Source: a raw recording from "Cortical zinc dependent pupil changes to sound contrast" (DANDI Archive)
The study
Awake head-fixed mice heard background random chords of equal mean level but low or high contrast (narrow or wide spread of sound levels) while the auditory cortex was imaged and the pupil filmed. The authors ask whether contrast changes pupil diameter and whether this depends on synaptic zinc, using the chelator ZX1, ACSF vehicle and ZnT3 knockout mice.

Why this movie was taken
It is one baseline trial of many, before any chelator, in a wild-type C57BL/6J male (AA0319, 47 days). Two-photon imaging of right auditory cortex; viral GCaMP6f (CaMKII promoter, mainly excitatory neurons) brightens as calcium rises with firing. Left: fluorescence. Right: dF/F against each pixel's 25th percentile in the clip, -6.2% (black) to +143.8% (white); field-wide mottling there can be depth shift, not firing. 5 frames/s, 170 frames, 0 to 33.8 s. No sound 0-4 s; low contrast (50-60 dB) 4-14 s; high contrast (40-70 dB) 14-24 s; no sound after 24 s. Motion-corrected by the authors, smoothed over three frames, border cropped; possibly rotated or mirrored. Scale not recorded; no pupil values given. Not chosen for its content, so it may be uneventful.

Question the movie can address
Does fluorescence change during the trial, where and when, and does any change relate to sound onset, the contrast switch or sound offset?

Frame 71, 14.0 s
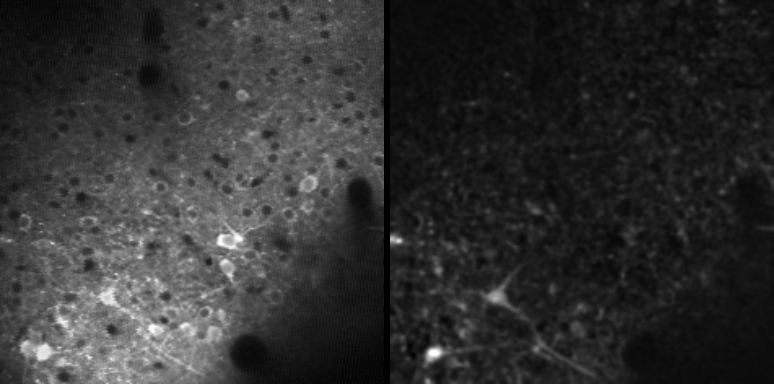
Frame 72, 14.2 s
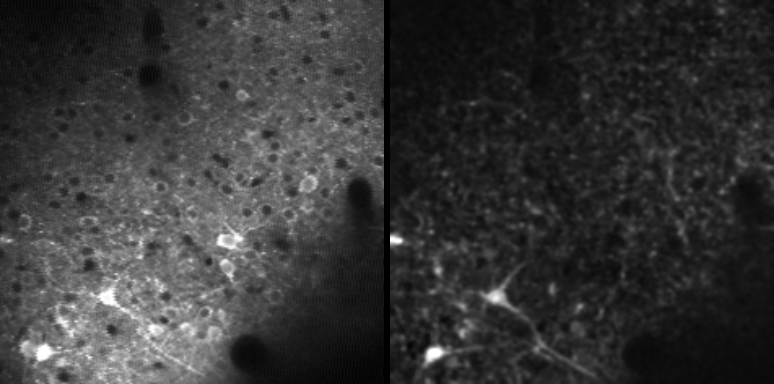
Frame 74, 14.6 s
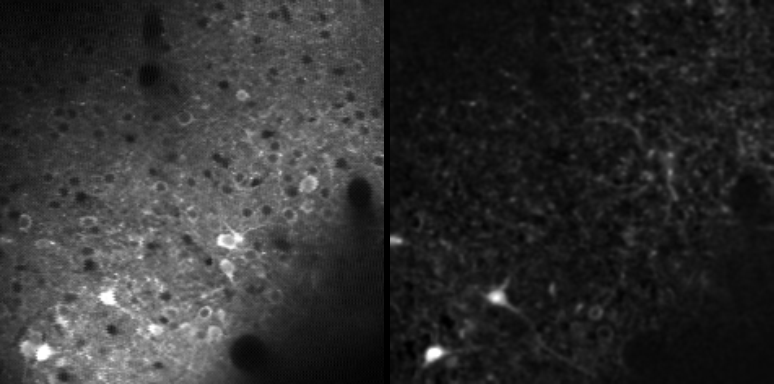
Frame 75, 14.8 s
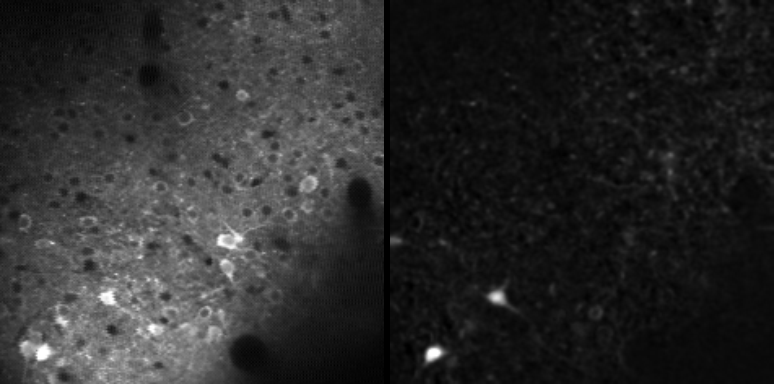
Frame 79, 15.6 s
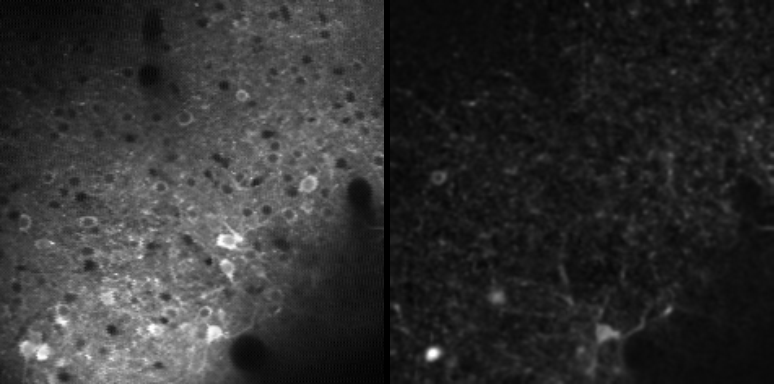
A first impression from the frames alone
A field-wide neuropil rise at the low-to-high contrast switch, with few somata joining. Seen: median dF/F goes from about 4% at 13.8 s to 14% at 14.2 s, the largest and most uniform rise of the clip. Vessels stay dark, most ring-shaped somata show no matching transient, and it is over by 14.8 s although high contrast continues. Inference: a brief shared synaptic or axonal input that is mostly subthreshold for local somata, from the louder chord elements, the change in statistics, or arousal. The rise depends on one coincidence and three-frame smoothing blurs its start.

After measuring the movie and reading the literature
Auditory cortex brightens when sound contrast rises
In 3 of 3 single trials from three mice, fine nerve fibres in auditory cortex brightened briefly when background sound switched from a narrow to a wide spread of loudness, across nearly the whole field in one mouse and part of it in two, while three other mice given the reverse switch showed little; the cause is untested, and the wide-spread sound is probably also a few decibels more powerful.

What cannot be tested comes first. No trial has a contrast switch without a level step, no mouse supplies both orders, and this mouse has no pupil or movement record. The cause of the event is therefore open.

The event itself is real. As chords went from low to high contrast, 92 of 98 tiles of the field brightened by more than 5%; no moment away from sound events exceeded 7 tiles. The median rose from 5.6% at 13.8 s to 15.1% at 14.2 s and fell to 3.5% by 15.0 s. Smoothing only spreads neighbouring frames, and undoing it leaves the steep rise at 14.0 s. A fixed per-pixel baseline cannot create a transient. No in-plane movement accompanies it; depth movement cannot be fully excluded. Few cell bodies stood out: 3 of 99 rings, plus three filled cells measured by hand.

The first reader left out a small ramp beginning about half a second before the switch, and later pulses at 15.6 s and near sound offset. Low-contrast onset gave no rise in this mouse.

The brightening appeared in 3 of 3 low-to-high movies (8.3, 4.9 and 5.8 points), each beyond every event-free moment tested in its clip, and was small in 3 of 3 high-to-low movies (1.0, 1.9 and 0.5). In the two repeats it covered 37 of 91 and 51 of 94 tiles. Those two alone give p = 0.014 to 0.038 depending on the null. Six mice cannot give better than p = 0.05 for direction, and direction is mixed with mouse and genotype. The result also depends on the measure: the knockout's slow high-to-low peak, in units of its own quiet clip, exceeds one low-to-high mouse, and p becomes 0.10. Similar rises occur in silence in other movies.

The simplest cause is loudness. Equal mean decibels is not equal power: a uniform 40-70 dB spread carries about 5.7 dB more mean power than 50-60 dB. Arousal or a sound-evoked twitch is the main rival. A flat pupil in one repeat and part-field brightening in both argue against it without excluding it.

'Mostly subthreshold input' goes beyond the data. Rings and neuropil rose equally, and neuropil light pools axons, dendrites and out-of-focus cells; a review notes that it contaminates somatic signals.

The source paper could not be read. The nearest paper opened excluded responses at contrast transitions because of strong transients. What is left as new is only that such a transient shows in bulk neuropil.

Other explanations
(1) Response to contrast itself, or unadapted gain just after the switch: about 10%. For: published cortical adaptation takes tens to hundreds of ms. Against: a level step predicts the same direction; no level-matched control.
(2) Arousal, whisking or a twitch, spontaneous or sound-evoked, as main cause: about 20%. For: no pupil or movement data here; whisking can be evoked by moderately loud tones and is represented in auditory cortex; pre-switch ramp; rises in silence; in 310 the listed 2-s pupil means go 164, 174, 202 across the switch. Against: flat pupil in 314; part-field restriction in 314 and 310. Pupil is too slow and coarsely binned to exclude a twitch.
(3) Depth shift or motion: about 7%. For: depth cannot be measured from one plane, and low-gradient, brightness-proportional change is not unlike one. Against: no in-plane shift, weak template correlation (0.15), gradient correlations 0.00 and -0.08, and filled cells brightening then decaying.
(4) Chance timing in this trial: about 8%. For: one trial per mouse; window chosen after seeing this trace. Against: two repeats.
(5) 'Mostly subthreshold input' (first reader): not supported. Rings and neuropil rose equally (9.2 and 8.4 points), as contamination alone would give; CaMKII-GCaMP neuropil mixes axons, dendrites and blurred cells at other depths.

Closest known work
Nearest, PMC10412650 (opened, passages): mouse auditory cortex spiking under random chords switching contrast. Gain falls quickly after low-to-high, and responses around transitions from silence or in contrast were excluded from one fit to avoid strong transients, so transients at the switch were known. Differs: spikes, no imaging or neuropil. Left as new: only that a switch transient is visible in bulk neuropil, 3 of 3 low-to-high trials.
PMC6965083 (opened, passages): PSTHs after switches in both directions; A1 adaptation median 175 ms. Differs: anaesthetised, electrophysiology.
PMC3133688 (opened, passages): ferret cortex, 86 ms to high and 157 ms to low contrast. Differs: test sounds, spikes.
PMC7191518 (opened, passages): gain control with PV manipulation; nothing on a switch neuropil response in passages read.
PMC13326863 (opened, passages): sound-evoked and spontaneous whisking in auditory cortex imaging; supports the arousal rival.
PMC6664352 (opened, one passage): neuropil contaminates somatic signals and would reflect local network activity.
PMC6230796, PMC5876454 (not opened; openings only): mouse contrast gain control; zinc and sound-evoked gain.

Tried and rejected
Smoothing as the cause of the early start: the steep rise deconvolves to the 14.0 s frame but a ramp remains. In-plane motion. A fixed sound-responsive patch shared by onset and switch: inconsistent. Brief neuropil pulses as unique to the switch: rejected. Strict direction selectivity in every measure: rejected, because the knockout peak breaks it in z units. A tile map for 15.6 and 24.2 s in a check used a baseline inside earlier pulses and is invalid. The ring detector found only 7 cells in the knockout and missed filled somata. Zinc dependence: not testable with one knockout trial in the other direction.

